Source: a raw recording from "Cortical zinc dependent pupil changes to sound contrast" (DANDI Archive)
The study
Awake head-fixed mice heard random-chord background sounds of equal mean level but low or high contrast (narrow or wide spread of sound levels) while auditory cortex was imaged and the pupil filmed. Zinc signalling was tested with the extracellular zinc chelator ZX1 or ACSF vehicle infused into auditory cortex, and with mice lacking the vesicular zinc transporter ZnT3.

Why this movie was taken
It is one trial of many, not chosen for what it shows. Female ZnT3 knockout mouse AA0340, 54 days old, after ZX1 infusion. Two-photon imaging of right auditory cortex, 5 frames/s, 170 frames, 0 to 33.8 s. Virally delivered GCaMP6f (CaMKII promoter, mainly excitatory neurons) brightens as calcium rises with firing. No sound 0-4 s; high contrast (40-70 dB) 4-14 s; low contrast (50-60 dB) 14-24 s; then no sound. Left: fluorescence. Right: dF/F against each pixel's 25th percentile in the clip, -6.9% (black) to +95.0% (white); field-wide mottling there can be depth shifts. Authors' motion-corrected copy, three-frame smoothing, border cropped; no bleaching correction stated. Scale not recorded; eye not shown; view may be rotated or mirrored.

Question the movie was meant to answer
Does fluorescence in cells or across the field change when sound starts, switches contrast or stops, or independently of these times?

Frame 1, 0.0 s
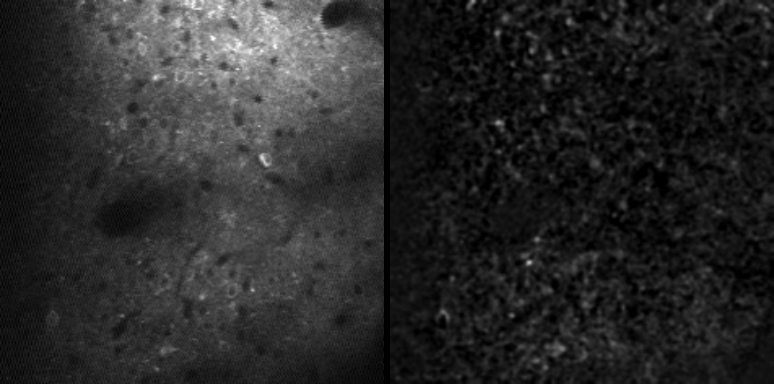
Excitatory neurons of auditory cortex, their GCaMP6f-filled cell bodies embedded in a dense neuropil of dendrites and axons, are sitting in silence near their baseline calcium. Firing opens voltage-gated calcium channels, and the indicator brightens within a few hundred milliseconds and fades more slowly, so it reports bursts better than single spikes. Several somata appear as rings because the indicator stays out of the nucleus. The small dark holes are probably unlabelled cells or capillaries in cross-section, and the larger dark patches probably lie in or under blood vessels.

In other work, auditory cortex neurons adjust their gain to sound contrast, and zinc co-released with glutamate from ZnT3-loaded vesicles modulates this excitability, partly by inhibiting NMDA receptors. This knockout lacks that vesicular zinc, so ZX1 should have little synaptic zinc to chelate, making the animal a test of the chelator's specificity.

Before sound, the dF/F map is mostly dark, with only scattered small specks and one faint ring-shaped soma near the dim margin above its own baseline. That ring could be spontaneous firing or a slight depth shift. The brightest ring in the raw image is not raised in dF/F, so its brightness probably reflects strong expression or steadily high calcium.

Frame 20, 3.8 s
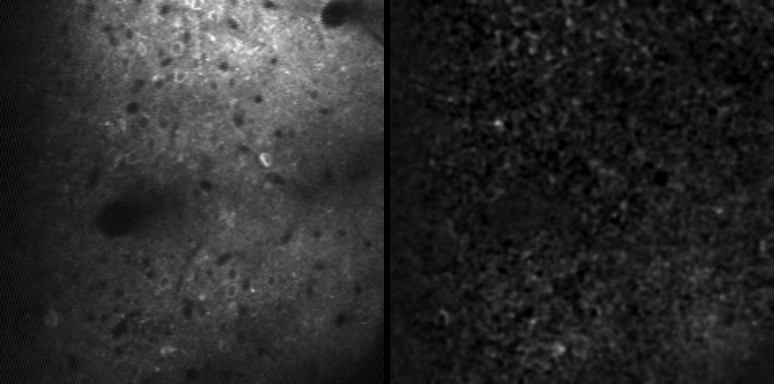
The auditory cortex stays near baseline through the silent period, with spontaneous activity limited to small, scattered sites and no coordinated response across the neuropil. One compact spot smaller than most somata, in the half of the field away from the dim margin, climbs from the first frames, is brightest near 1.4 s (about 30% above baseline) and is mostly back down by 2.6 s. That rise and fall fits a calcium event in a small process or cell, although a small tissue shift could also carry a bright structure into focus. A thin streak nearby appears at 0.6 s and fades within about a second, perhaps a dendrite active along part of its length.

The ring-shaped soma near the margin stays modestly raised throughout. A single GCaMP6f transient would have decayed, so repeated firing or a steady offset in focus is likelier than one burst. A faint, diffuse lift begins in one lower corner at 3.8 s. It cannot be placed safely before the sound, because the three-frame smoothing mixes in the next frame, at sound onset.

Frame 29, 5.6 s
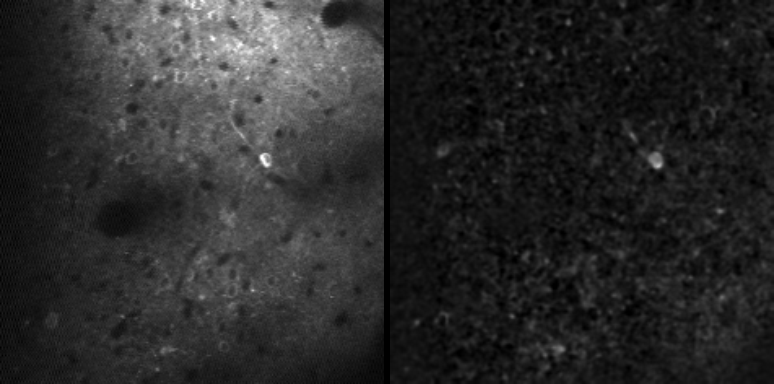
Cortical tissue brightens weakly and briefly as the high-contrast sound starts, and one neuron, the one with the brightest soma, then begins firing strongly. Around 4.0-4.4 s the neuropil rises by about 2%, mainly in the half of the field away from the dim margin, and is back by 5.0 s. The pattern of cells hardly changes, so shared synaptic input is plausible, but the rise is only a little larger than fluctuations seen in silence.

The bright neuron and one soma near the dim margin step up with it, both reaching about 15% by 4.4 s. The margin soma then weakens, while the bright neuron stays below 20% until 5.2 s and steepens to nearly 40% by 5.6 s. Its rise extends into an attached process, probably a dendrite into which spikes back-propagate and open calcium channels.

The early step fits a sound-onset response. The larger, later rise fits accumulating spikes or a separate burst, and one trial cannot exclude spontaneous firing. A dark patch beside the bright soma fills in around onset, so a small tissue shift may contribute to the early change, but a shift alone poorly explains the soma and process brightening together.

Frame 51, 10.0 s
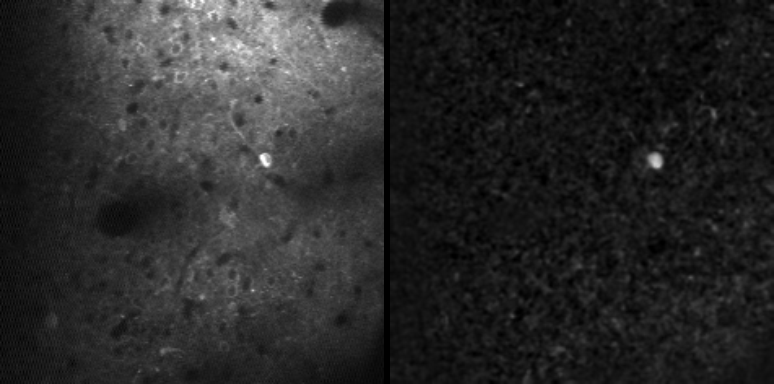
The brightest neuron keeps firing through the first six seconds of high-contrast sound. Its soma holds near 50% above baseline, sags to about 40% by 7.8-8.0 s, climbs to its strongest so far, near 70%, at 9.0-9.2 s and eases to about 55% by 10.0 s. GCaMP6f would have largely decayed over four seconds after one burst, so repeated spiking must be replenishing the calcium.

Its long process dims with the sag and brightens again by 9.2 s, and a second, fainter process shows near 8.6 s, which supports spikes invading the dendrites. By 10.0 s the long process has faded more than the soma, probably because thin dendrites clear calcium faster, though a small focus shift could also hide it.

Elsewhere activity is local: the margin soma is back near baseline by 6.4 s, and a spot near the bottom edge rises from about 5.6 s, holds through 6.2-7.0 s and decays slowly over the next second and a half. That longer course fits several calcium entries in a small process better than one flash. The neuropil shows no sustained rise, so this cell's prolonged activity is not a population response, and its link to the sound remains unproven.

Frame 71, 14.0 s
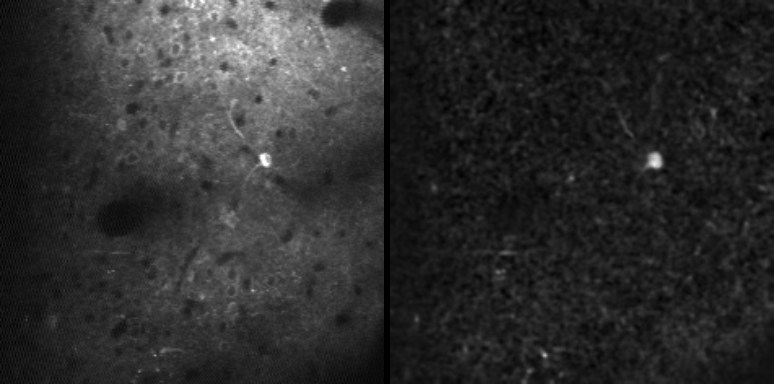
The brightest neuron stays active through the end of the high-contrast sound. Its soma brightens around 10.6 s, and the long process and a short stub on the opposite side brighten with it, which fits another burst of spikes invading the dendrites. The soma then sags to about 50% by 13.4 s but stays well above baseline, so firing probably continues at a lower rate.

By 14.0 s the soma has risen again to about 65%, the stub has become a longer process and the long dendrite is sharper. The soma's outline also changes and thin streaks appear elsewhere, so a small shift in depth may contribute. This frame sits right at the contrast switch, so it cannot by itself be read as a response to low contrast.

The neuropil, quiet for most of this period, starts to brighten in most of the field at the end: it creeps up from about 13.4 s, before the switch, and by 14.0 s is almost 3% above its level at 13.2 s. A compact spot on the dim-margin side of the bright neuron rises over the same steps. A separate spot at the bottom edge flashes between 12.4 and 13.2 s, perhaps a brief transient in a small process.

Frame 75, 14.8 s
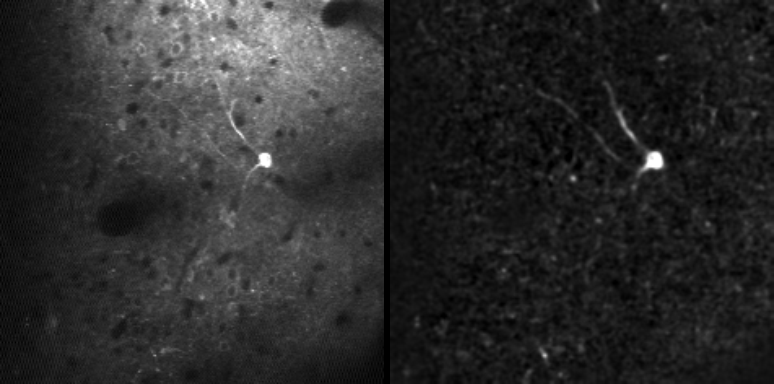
The brightest neuron fires its strongest burst yet just after the switch to low contrast, and the tissue around it brightens briefly at the same moment. Its soma climbs between 14.0 and 14.4 s to the top of the dF/F scale and stays there through 14.8 s, so any further rise is hidden. The long dendrite brightens over the same steps, and a second, thinner process aimed at the soma emerges by 14.2 s and is continuous by 14.4 s. This fits back-propagating spikes opening calcium channels across several branches.

The neuropil rises over the whole field, peaking at 14.2-14.4 s more than 3% above its level at 13.2 s and mostly subsiding by 14.8 s. A compact spot on the dim-margin side of the neuron reaches about 40% and stays up. A shared input at the switch could do all this. Some tissue movement probably contributes, since dark gaps appear in nearby neuropil, but it poorly explains the sustained rise in the soma together with two dendrites.

The timing fits a response to the contrast switch, but the cell also burst during steady sound, the field had begun creeping up slightly before 14 s, and smoothing blurs the exact onset, so coincidence remains possible.

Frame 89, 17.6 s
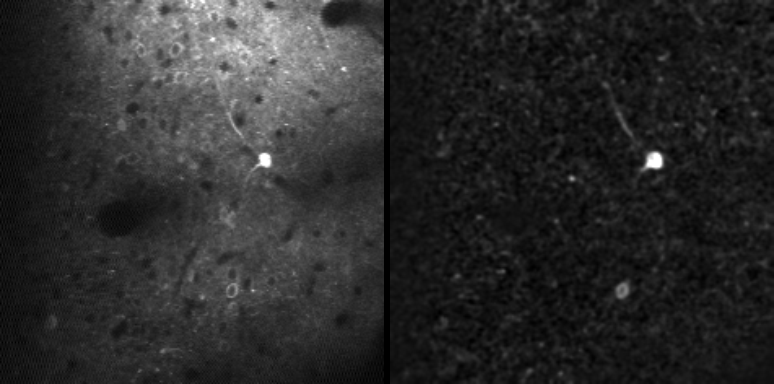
A second excitatory neuron starts firing more than three seconds into the low-contrast sound, while the brightest neuron's burst winds down in its dendrites. The new cell, far below that soma and near baseline at 16.6 s, is faint at 17.2 s and a clear ring by 17.6 s. The rise follows the cytoplasm around an indicator-free nucleus, and its surroundings do not change with it, so a calcium transient is likelier than refocusing. It comes too late for a simple response to the switch and may be spontaneous.

The brightest neuron's thin dendrite fades first, nearly lost by 16.6 s. The long dendrite and the opposite process hold until about 16.4 s, so the latter's dimming at 14.8 s was temporary, and both weaken by 17.2 s. The soma stays at the top of the scale, which can hide a decline. Firing has probably slowed, with thin branches clearing calcium faster than the larger soma.

The compact spot on the dim-margin side, raised since the switch, stays 30-50% above baseline until 17.4 s, so a small process or cell there probably keeps admitting calcium, unless a lasting focus change holds it in view. The neuropil has settled and shows no new coordinated rise.

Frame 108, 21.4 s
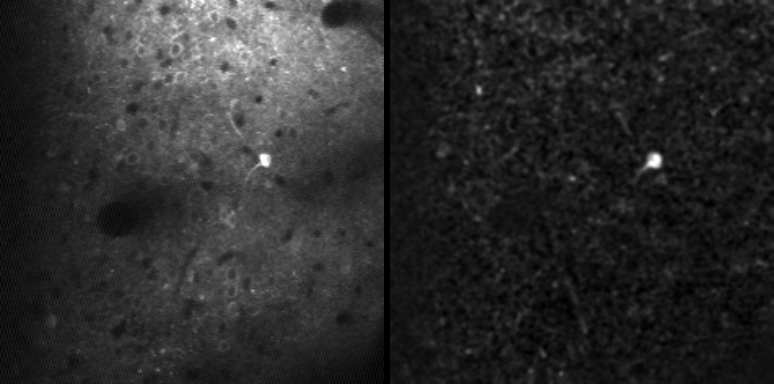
The second neuron's activity proves to be one brief event, not the start of sustained firing. Its ring has lost about half its signal by 17.8 s and is gone by 18.2 s, in the raw image as well as in dF/F. In virally labelled visual cortex GCaMP6f transients halve in roughly a third of a second [PMC4177405], so this fits a few spikes, though so short an appearance leaves a small focus shift harder to exclude.

The brightest neuron remains loaded with calcium well into the low-contrast sound. Its soma stays near the top of the scale and only by 20.8-21.4 s shows a duller rim, so continued firing probably slows the decline. Its long dendrite is nearly lost at 18.2 s, stays weak, brightens along its length at 20.8 s and fades again by 21.4 s. A small burst could do this, but the soma does not rise with it. Patchy neuropil brightening and a thin streak elsewhere also appear around then, so refocusing is at least as likely.

The compact spot on the dim-margin side falls by 18.0 s and flickers up again near 19.8 s, when spots near the bottom edge also brighten and the whole field lifts by about 1.5% for under a second. No sound event falls there, so the tissue can brighten together without a change in the sound.

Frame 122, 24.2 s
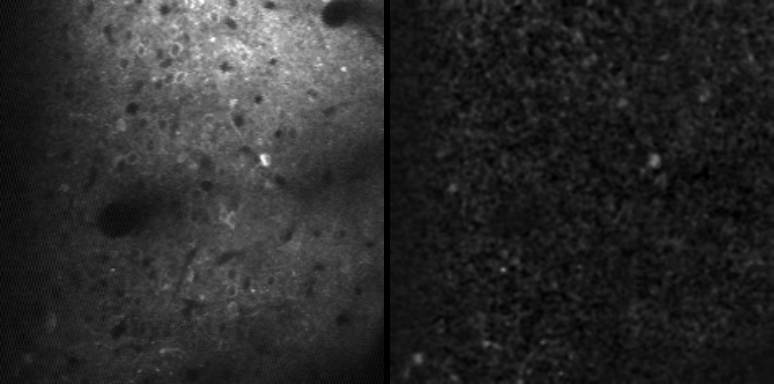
The brightest neuron is recovering from its long burst, beginning while low-contrast sound still plays. Its soma loses calcium steadily from about 21.4 s, and its long dendrite shrinks to a short stub by 22.4 s. By 24.2 s, just after the sound stops, the soma is only modestly above baseline. Firing has probably slowed or stopped, letting pumps and exchangers extrude calcium faster than spikes admit it. The fall starts well before the sound stops, so the offset did not cause it.

The compact spot seen in the silent period lights up again below and to the dim-margin side of this soma, holding near 25% from about 22.0 to 23.6 s and gone by 24.2 s. Its return during steady sound suggests a small cell or process with recurring spontaneous calcium entry.

Two other cells above the bright soma flash together at 23.8 s and fall to about a third of that peak by 24.2 s. One is a ring-shaped soma. The other, faint from about 22.8 s, is a compact body lying along the outer part of the bright neuron's long dendrite, and whether the two are connected cannot be told here. Brief firing from shared input is plausible, though a focus shift cannot be excluded. Both were bright before 24 s, which argues against an offset response. The neuropil brightens in one patch at 22-23 s but shows no field-wide change at offset.

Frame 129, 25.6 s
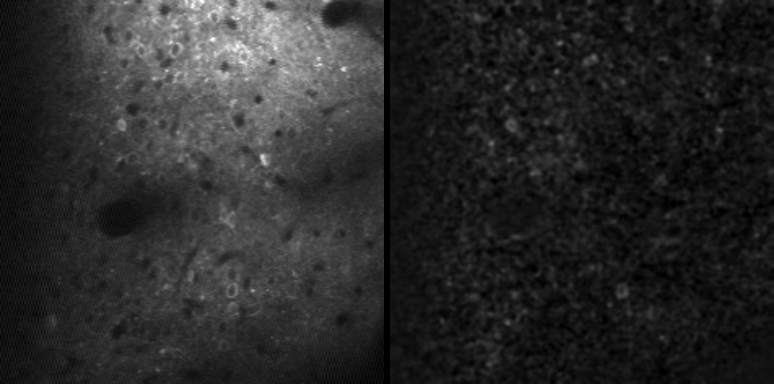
The brightest neuron completes its recovery after the sound stops. Its soma dims steadily from 24.2 s and is near baseline by 25.2-25.4 s, continuing the fall that began during low contrast, which fits calcium extrusion with little new firing. A faint patch just beside it lingers, perhaps part of the process on that side or slightly shifted tissue.

Two separate ring-shaped somata brighten by 25.6 s, one toward the dim margin and one far below the bright cell, in the same place as the second neuron active at 17.6 s. Both could be firing, but other rings sharpen and a process fades from the raw image, so a depth shift is at least as likely. Their appearance about 1.6 s after offset is late for a direct response.

The neuropil shows only weak patches and, if anything, dims slightly across 24 s, so there is no coordinated offset response.

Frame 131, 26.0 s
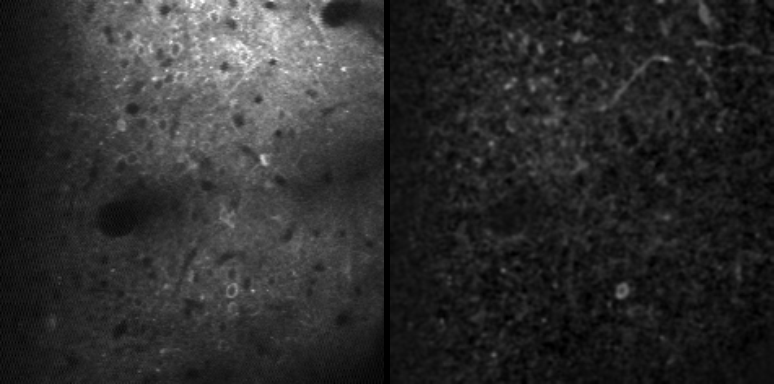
The neuron far below the recovered bright cell is firing about two seconds after the sound stopped. Its ring strengthens sharply at 25.8 s and remains bright at 26.0 s, with the signal following the cytoplasm and little matching change around it. This makes a calcium transient more likely for this cell than the focus shift I weighed equally at 25.6 s. It was probably also the cell active at 17.6 s, so recurring spontaneous firing is plausible. The soma toward the dim margin fades instead.

At 26.0 s a long, curved process appears along its whole length, with other streaks near the upper corner and no obvious parent soma. A dendrite or axon filling with calcium could do this, but the edge of the nearby vessel brightens too, somata in the raw image lose sharpness and dark outlines shift. Tissue movement carrying processes into focus is therefore likelier. The weak, patchy neuropil changes are not evidence of a coordinated offset response.

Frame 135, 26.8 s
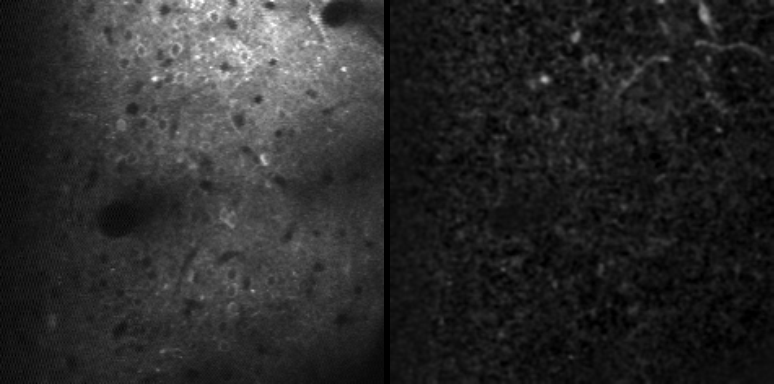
Brain movement, rather than firing, probably drives most of the change about two to three seconds after the sound stops. The curved process, a second process near the vessel and the vessel's edge brighten together, peak around 26.2-26.4 s and dim by 26.8 s, while nearby somata show sharper rings. The neuropil in the upper half of the field mottles with them, and the resting pattern of cells is more altered here than at any other moment. Dendrites or axons could share a brief calcium transient, but this exchange of structures fits the tissue shifting in depth and partly returning.

The far-below neuron is different. Its ring falls by about half between 26.0 and 26.2 s and is nearly gone by 26.4 s, much the same rise and fall as its event at 17.6 s and within the range of GCaMP6f decay. It lies in the part of the field that changes least, so a second brief burst of firing remains likelier than refocusing.

One compact spot left of the curved process stays bright at 26.8 s as the process fades, possibly a local calcium rise. The neuropil shows no sustained offset response.

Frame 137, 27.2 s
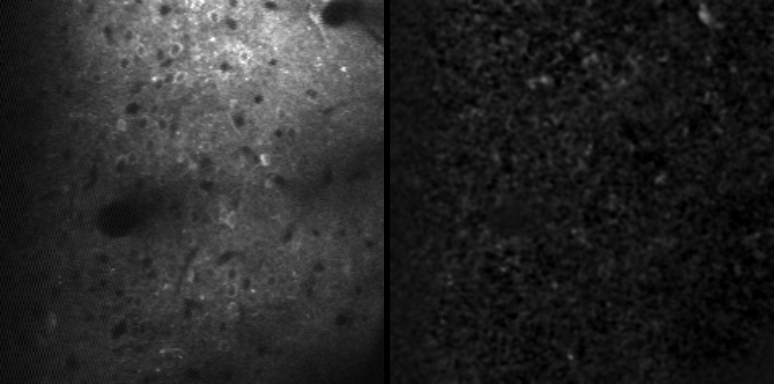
The cortex is settling back toward its earlier focal plane, and with no sound playing the excitatory neurons sit close to baseline. The curved process and the one near the vessel fade together from their peak at 26.4 s and are almost gone by 27.0 s, each along its whole length. GCaMP6f in a thin process can fall that quickly, so the speed alone does not decide the cause, but the pattern of resting cells recovers over the same steps and the neuropil drops below its level before the shift. Tissue carrying both processes back out of focus is therefore likelier. The vessel edge is still raised at 27.2 s, so the return may be incomplete.

The compact spot left of the curved process lags, holding until about 26.8 s and fading gradually through 27.2 s. That suits calcium clearing from a small process or cell, though it could be refocusing too. A faint patch just beside the formerly brightest neuron strengthens slightly, but its soma stays near baseline, so renewed firing is not evident. The neuropil shows no coordinated rise.

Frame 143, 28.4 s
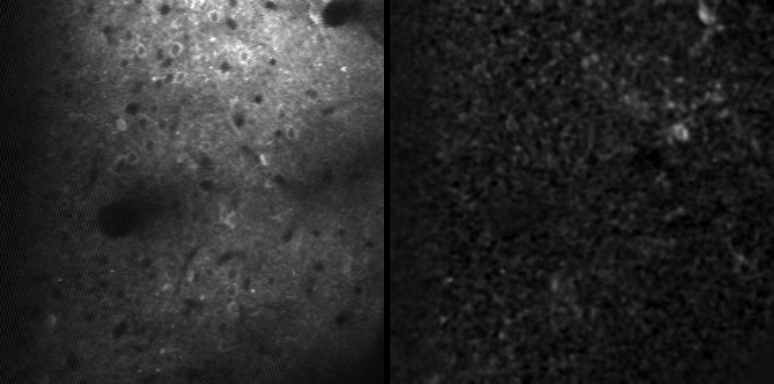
With no sound playing for more than four seconds, a small patch of cortex brightens around one excitatory neuron near the formerly brightest one. Its ring-shaped soma is at baseline at 28.0 s, faint at 28.2 s and clear by 28.4 s, fast enough for the onset of a GCaMP6f transient. Nearby neuropil brightens in patches over the same two steps, which could mean locally shared spontaneous input. However, more rings stand out in the raw image and fine processes near the bottom edge fade, as at 25.6 s, so a depth shift is about as likely, and whether the signal decays slowly or vanishes abruptly will help separate the two.

Another soma, one of the bright rings in the raw image, rises weakly from 27.4-27.6 s, is clearest at 27.8-28.0 s and fades by 28.4 s. A small transient is plausible for it. The formerly brightest neuron stays near baseline. Nothing here is timed to sound offset, and the rise is not field-wide.

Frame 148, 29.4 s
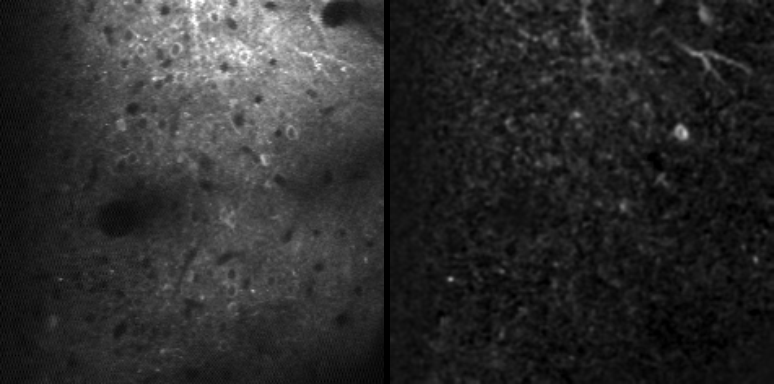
The neuron near the formerly brightest cell has two rises in quick succession in silence, while a branched process, probably a dendrite, comes into view above it. Its soma stays bright at 28.6 s, weakens to about half by 29.0 s without disappearing, then climbs again to a crisp ring by 29.4 s. That partial decay fits a brief GCaMP6f transient renewed by more spikes, and the patchy neuropil around it fades by 29.0 s without fully returning, so the second rise is more local to the cell.

The branched process appears along much of its length at 29.2 s and strengthens by 29.4 s, as does a separate process near the top edge. Spikes invading dendrites could do this, but the two are apparently unconnected and several somata lose contrast in the raw image, as at 26.0-26.2 s. Another depth shift is therefore likelier, and may sharpen the neuron's ring too.

The compact spot below the formerly brightest soma, the same site that was active at 22-24 s, starts rising again from 28.6 s and reaches about 25% by 29.4 s. Another small process brightens only briefly, around 28.6-28.8 s. The neuropil brightens in patches with the shift, not as a response timed to any sound.

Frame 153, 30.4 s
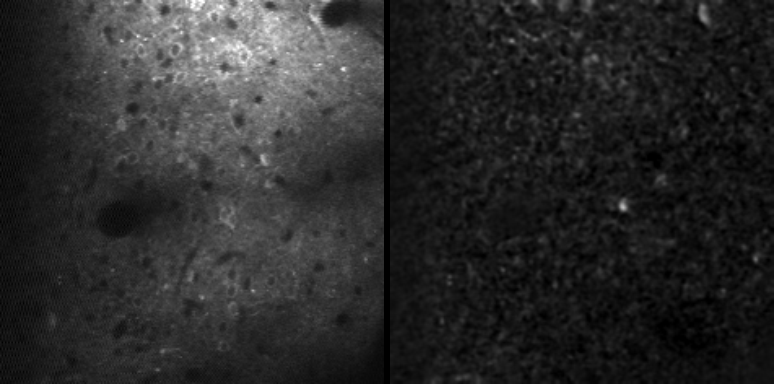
The neuron near the formerly brightest cell loses its signal in silence, while a compact spot below it, probably part of a small cell or process, gains calcium. The neuron's ring is still strong at 29.6 s, drops by 29.8 s and is only a faint trace by 30.0-30.4 s, which fits GCaMP6f decay after a short burst. However, the branched process fades over the same steps and is gone by 30.0 s, and the one near the top edge disappears too. With the ring also lost from the raw image, tissue returning in depth probably speeds the neuron's dimming.

The compact spot holds near 25% until 29.8 s and then climbs to almost 50% at 30.4 s, after the processes have faded. It is the same site that rose near 1.4 s and again at 22-24 s, so recurring calcium entry in one small structure is plausible, although slow refocusing remains possible. The formerly brightest neuron shows no renewed rise, and the neuropil no lasting one. More than six seconds after offset, this activity looks spontaneous.

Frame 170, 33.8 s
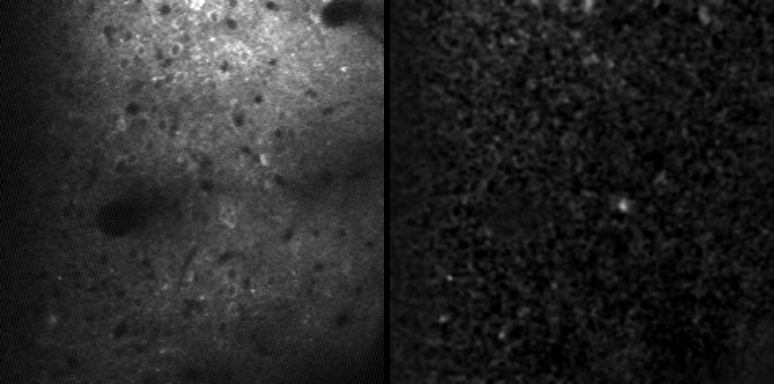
The compact spot keeps its calcium high, or regains it, through the last silent seconds, while the formerly brightest neuron stays quiet. The spot dips around 31.0-31.2 s, recovers by 31.6 s, climbs to its strongest of the clip, about 65%, at 33.4 s and has lost about a third of that by 33.8 s. One GCaMP6f transient would have largely decayed, so repeated calcium entry in a small cell or process is plausible, although its fixed place and shape also allow a lingering focus offset.

The neuron near the formerly brightest cell regains a faint ring at 31.0-31.6 s, peaks weakly at 32.6 s and is nearly gone by 33.8 s, perhaps from a few spontaneous spikes. The formerly brightest soma lies at or below its reference level, so its recovery has held. Small spots near one lower corner appear late and cannot be followed further.

The clip ends without a coordinated neuropil response in these last seconds. Its clearest activity was one neuron's prolonged firing during sound, suggestive in timing but unproven by one trial.

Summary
Excitatory neurons of auditory cortex admit calcium when they spike, and GCaMP6f brightens, then fades as pumps and exchangers clear it. In the silent period (0-4 s) they stayed near baseline apart from small, brief events. At sound onset the neuropil brightened by about 2% for under a second, and one neuron, the brightest in the raw image at rest, rose to about 15% by 4.4 s and strongly by 5.6 s. It stayed active through high contrast, probably by repeated spiking, and its dendrite often brightened with the soma. At the switch to low contrast the whole field brightened briefly by about 3%, while this soma reached the top of the dF/F scale (14.4-14.8 s), two or more processes brightened, and a compact spot on its dim-margin side rose and stayed up until 17.4 s. The soma declined from about 21.4 s, while sound continued, and was near baseline by 25.2-25.4 s. Other signals were scattered: a ring-shaped soma flashed at 17.6 s and again at 25.8 s, and a second compact spot, below the bright soma, was active at about 1.4 s, at 22-24 s and from 28.6 s to the end. Processes appearing and vanishing together around 26-27 s and 29-30 s probably reflect tissue moving in depth.

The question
The movie answers this partly. Fluorescence rose weakly across much of the field at onset (4.0-4.4 s) and across all of it at the switch (14.0-14.6 s), but not at offset. The pattern of cells was steady at onset and changed only slightly at the switch, so neuropil activity is plausible. However, the onset rise barely exceeds fluctuations in silence, the field began creeping up just before the switch, and lifts of 1.5-3% also came near 19.8, 26.2 and 29.6 s. Single trials from other mice show field rises near some sound events, but not consistently the same ones and sometimes with movement. One neuron changed near the same two events. Its decline began more than two seconds before offset, so the end of sound did not trigger it. The pupil shrank slowly through the trial without a jump at onset or switch in its two-second means. Other changes, such as the soma at 17.6 s, the pair at 23.8 s and the late spot, had no clear link to sound times. One trial cannot separate evoked from spontaneous firing, or show an effect of ZX1 or ZnT3 loss.

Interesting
1. One neuron stayed active for most of the sound while its neighbours were largely quiet. It could be a sustained sound-driven cell, a spontaneous burster or a cell with unusual calcium handling caused by high indicator expression. I am confident of the long elevation, but not of its cause. Repeated trials, silent trials, reversed contrast order and targeted electrical recording would test this.

2. This neuron's dendrites usually dimmed before its soma (10.0 s, 16.6-18.2 s). Faster clearance from thin branches or fewer spikes invading them could explain it. I am moderately sure of the order, since the saturated soma and depth shifts complicate it. Fast imaging of soma and dendrite in several planes, with a calcium-independent red marker, would help.

3. One compact spot rose three times at the same place, near 1.4 s and 22-24 s and then from 28.6 s to the end, peaking at 33.4 s. Two of these were in silence and one in steady sound, so recurring spontaneous calcium entry in a small cell or process is plausible, but lingering defocus remains possible. A structural marker with volumetric imaging could identify it and exclude movement.

